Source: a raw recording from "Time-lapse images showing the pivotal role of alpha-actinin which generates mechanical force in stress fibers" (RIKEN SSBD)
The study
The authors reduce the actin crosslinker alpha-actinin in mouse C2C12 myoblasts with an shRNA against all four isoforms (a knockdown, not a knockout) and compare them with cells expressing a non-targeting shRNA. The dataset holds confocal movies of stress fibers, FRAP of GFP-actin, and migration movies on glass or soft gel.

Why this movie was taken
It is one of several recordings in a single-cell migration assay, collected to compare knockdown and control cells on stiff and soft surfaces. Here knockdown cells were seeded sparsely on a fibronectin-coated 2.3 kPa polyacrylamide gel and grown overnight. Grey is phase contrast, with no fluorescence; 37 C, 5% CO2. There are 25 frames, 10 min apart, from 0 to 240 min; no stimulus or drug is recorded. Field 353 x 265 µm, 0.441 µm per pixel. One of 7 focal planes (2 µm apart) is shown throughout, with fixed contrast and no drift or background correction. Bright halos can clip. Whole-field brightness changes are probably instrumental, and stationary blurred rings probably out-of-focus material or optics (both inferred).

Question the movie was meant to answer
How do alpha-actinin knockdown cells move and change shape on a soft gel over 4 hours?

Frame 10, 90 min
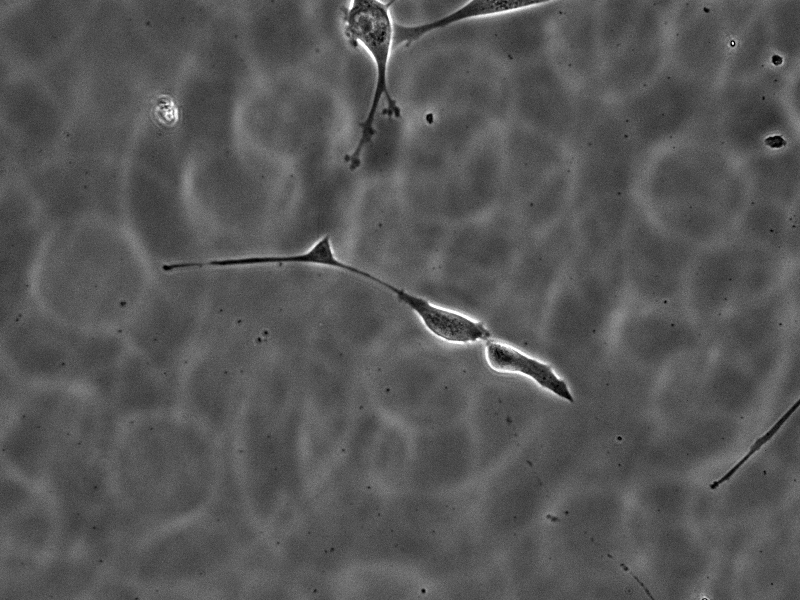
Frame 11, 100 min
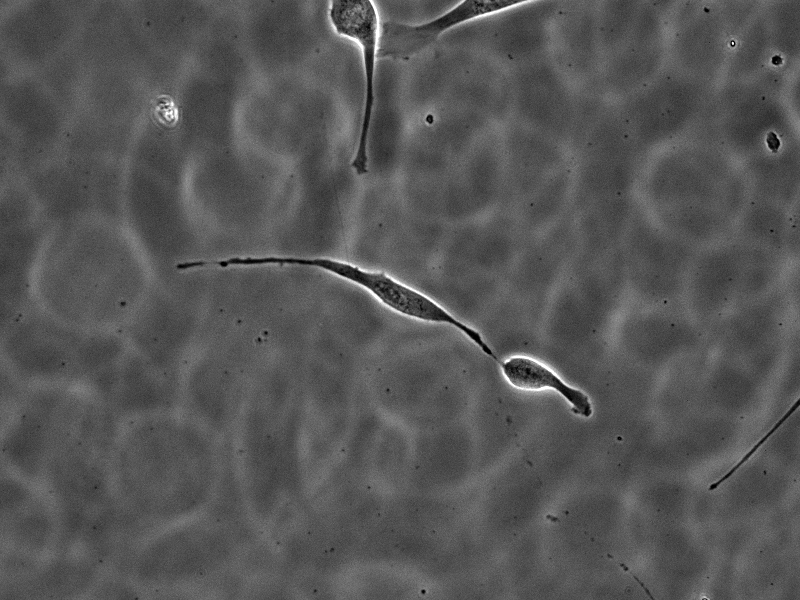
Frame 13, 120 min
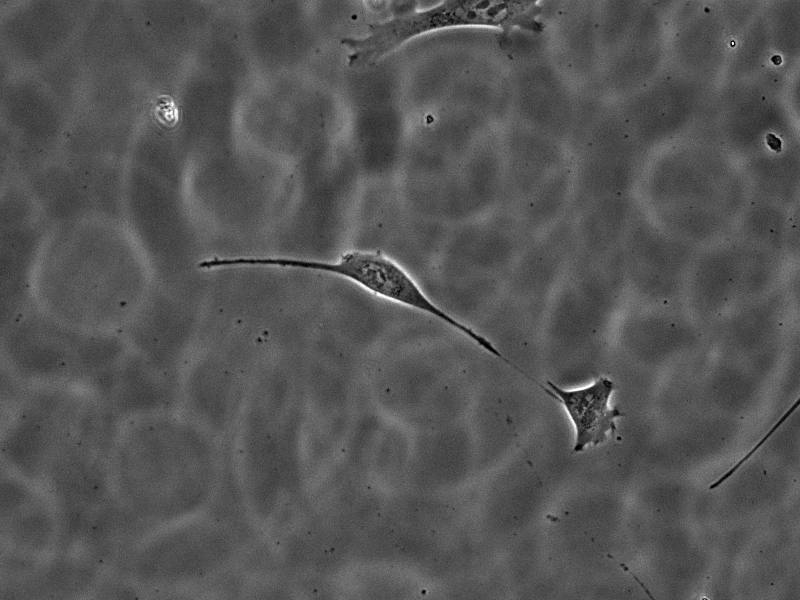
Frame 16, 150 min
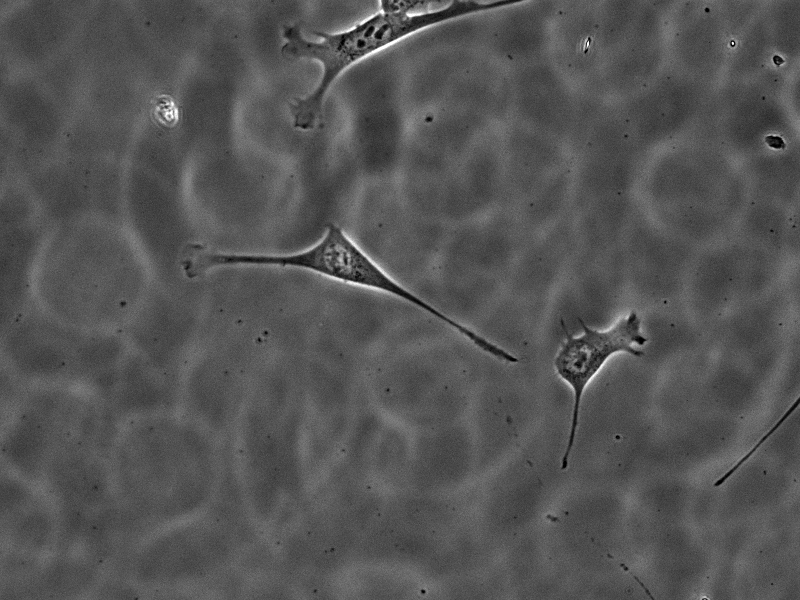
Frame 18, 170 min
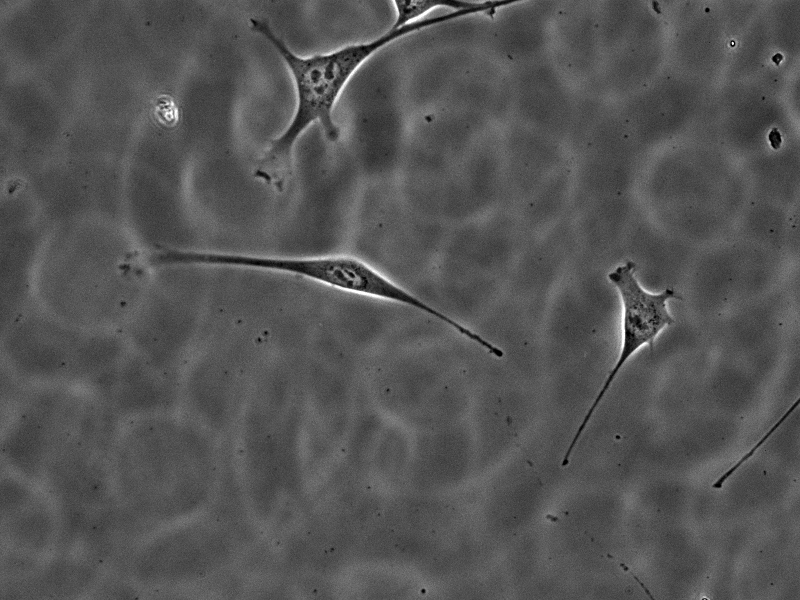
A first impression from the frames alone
The sister bridge refills and shortens just before it disappears, so separation follows apparent slackening rather than peak stretch. Seen: the daughters stretch the thread to over 30 µm by 120-130 min. By 140 min the front daughter's attachment has moved back toward its sister by roughly 10 µm, the rear daughter's tail has thickened outward along the thread, leaving only about 10 µm thin, and the front daughter carries short spikes on its bridge-facing side. The thread is gone at 150 min. Simple rupture by pulling predicts progressive thinning up to the break. Established: in HeLa cells, release of bridge tension has been reported to promote ESCRT-III assembly and abscission (Lafaurie-Janvore et al. 2013). Inference: the front daughter's sideways turn may relax the bridge and permit abscission, so a change of migration direction could time the end of division. Alternatively the bridge was sealed earlier and only a remnant let go. Any role of the knockdown is unknown.

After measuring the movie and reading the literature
Sister-cell thread shortens before it disappears
In one of four dividing muscle-precursor cells, the thin thread joining the two new cells became clearly shorter in the last ten-minute step before it vanished, but whether it went slack, or whether that helped the cells part, could not be tested.

What cannot be tested comes first: this movie has no midbody, ESCRT or microtubule marker, no tension measurement, and one frame per 10 min. Whether the thread was relaxed, when it was cut, and whether shortening helped the cells part are all open.

A knockdown myoblast on soft gel divides between 70 and 80 min, and its daughters stay joined by a thread until 140 min; at 150 min none is visible. The first reader proposed that the thread refilled and shortened just before, so parting followed slackening.

The shortening is real in this division, 1 of 4 followed to parting. The field does not drift. From the rear tail end to the front daughter's edge the thread spans about 36 um at 120 min, 34 um at 130 min and 17 um at 140 min. The drop comes mainly from the front daughter, whose bridge-facing edge moves about 13 um. A change of focus cannot produce that, though the single displayed plane could affect how thin the thread looks and when it is lost.

The rest needs correcting. The rear tail grew outward only 4-5 um. A dark segment beside the front daughter from 110 to 130 min is matched by one next to the rear tail at 140 min, probably the same one displaced. The thread is straight in projection (arc/chord about 1.01; slack in depth would be invisible), and the bodies do not approach (127 and 125 um apart). A faint 7 um stretch at detection limit lies beside the front cell at 140 min, and by 150 min the rear remnant has apparently pulled back about 10 um. Early cutting with a remnant letting go, or rupture near the front cell, fit at least as well as relaxed abscission.

None of three other divisions shows shortening. One control thread is straight and about 22 um long, then replaced by a 48 um gap. In the other control a daughter also pushes ruffles toward her sister, yet the thread does not shorten, which counts against spreading as a sufficient cause. The third, a knockdown, lengthens slightly and is then obscured by crowding. Sampling could hide brief shortenings.

The principle is published: in HeLa, daughters move together and compress the bridge before abscission (review PMC9730121). Rupture by stretch is published for fibroblasts (PMC5823655), and mouse fibroblasts can divide without midbody ESCRT (PMC7142149). The presumed source paper could not be opened; the record does not mention division.

Verdict: a genuine single-case shortening, probably from one daughter respreading; its role in parting is undetermined.

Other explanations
Rivals 1-3 concern how parting happened; they are not fully exclusive.
1) Tension release permitting abscission (HeLa mechanism, PMC9730121). For: shortening seen in the last frame before parting, compatible with 10-15 min. Against: straight in projection, bodies not approaching, 0 of 3 other divisions, no marker. ~0.15.
2) Already cut or sealed, only a remnant or adhesive strand let go. For: thread near detection limit in f13-f14; the front-side dark segment appears to leave the front cell between f14 and f15. Against: continuous faint line still traceable in f13-f14. ~0.4.
3) Mechanical rupture or detachment near the front cell. For: thin ~7 um stretch there in f15, ~10 um withdrawal by f16, control 0204_3 thread lost at ~22 um with a wide gap, rupture known in fibroblasts (PMC5823655). Against: greatest length was at 120-130 min, before the last connected frame. ~0.35.
4) Imaging artefact. Single focal plane may affect apparent thinning and disappearance; drift (<0.1 px) cannot explain 13 um edge motion. ~0.03 for the shortening.
5) Knockdown effect: untestable with two knockdown and two control divisions. Lower traction in knockdown cells (PMC11347286) makes it conceivable only.

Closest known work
NEAREST: PMC9730121 (opened, passages read), review: in HeLa (Lafaurie-Janvore 2013) daughters stop moving apart ~10 min before abscission, then move toward each other with compressed bridges; abscission follows tension release by 10-15 min; Y27632 gives abscission within 20 min versus 65. Same: bridge shortens before parting. Differs: HeLa, microtubule marker, buckled bridges, causality tested. Left as new: only one example in a myoblast on soft gel where one edge spreads without the bodies approaching. The 2013 paper was not found.
PMC5823655 (opened): human fibroblasts replated after suspension part by stretch rupture without ESCRT, >95% on 64 kPa, 40% on 0.5 kPa within 9 h. Differs: midbody proteins lost beforehand.
PMC7142149 (opened): mouse fibroblasts divide without Cep55 or ESCRT-III at the midbody, also on low-stiffness substrate.
PMC4571092 (opened): dermal fibroblasts fail abscission on 1.6 kPa gel, mesenchymal stem cells do not.
PMC11347286 (opened): alpha-actinin depletion lowers C2C12 traction; no division in the passages read.

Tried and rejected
Automatic tracing jumped along halos in f11, f12, f16, f17; replaced by hand waypoints with local refinement. Slackness by arc/chord: no in-plane buckling. Body approach: none. A small dark dot on the thread (f14 at 523,369; f15 at 527,366; absent in f16) could be a midbody or debris. Drift excluded. Whole-field brightness varies slowly by ~5 grey levels, too little and too smooth to matter. Searches for myoblast division or the source paper returned no open text.

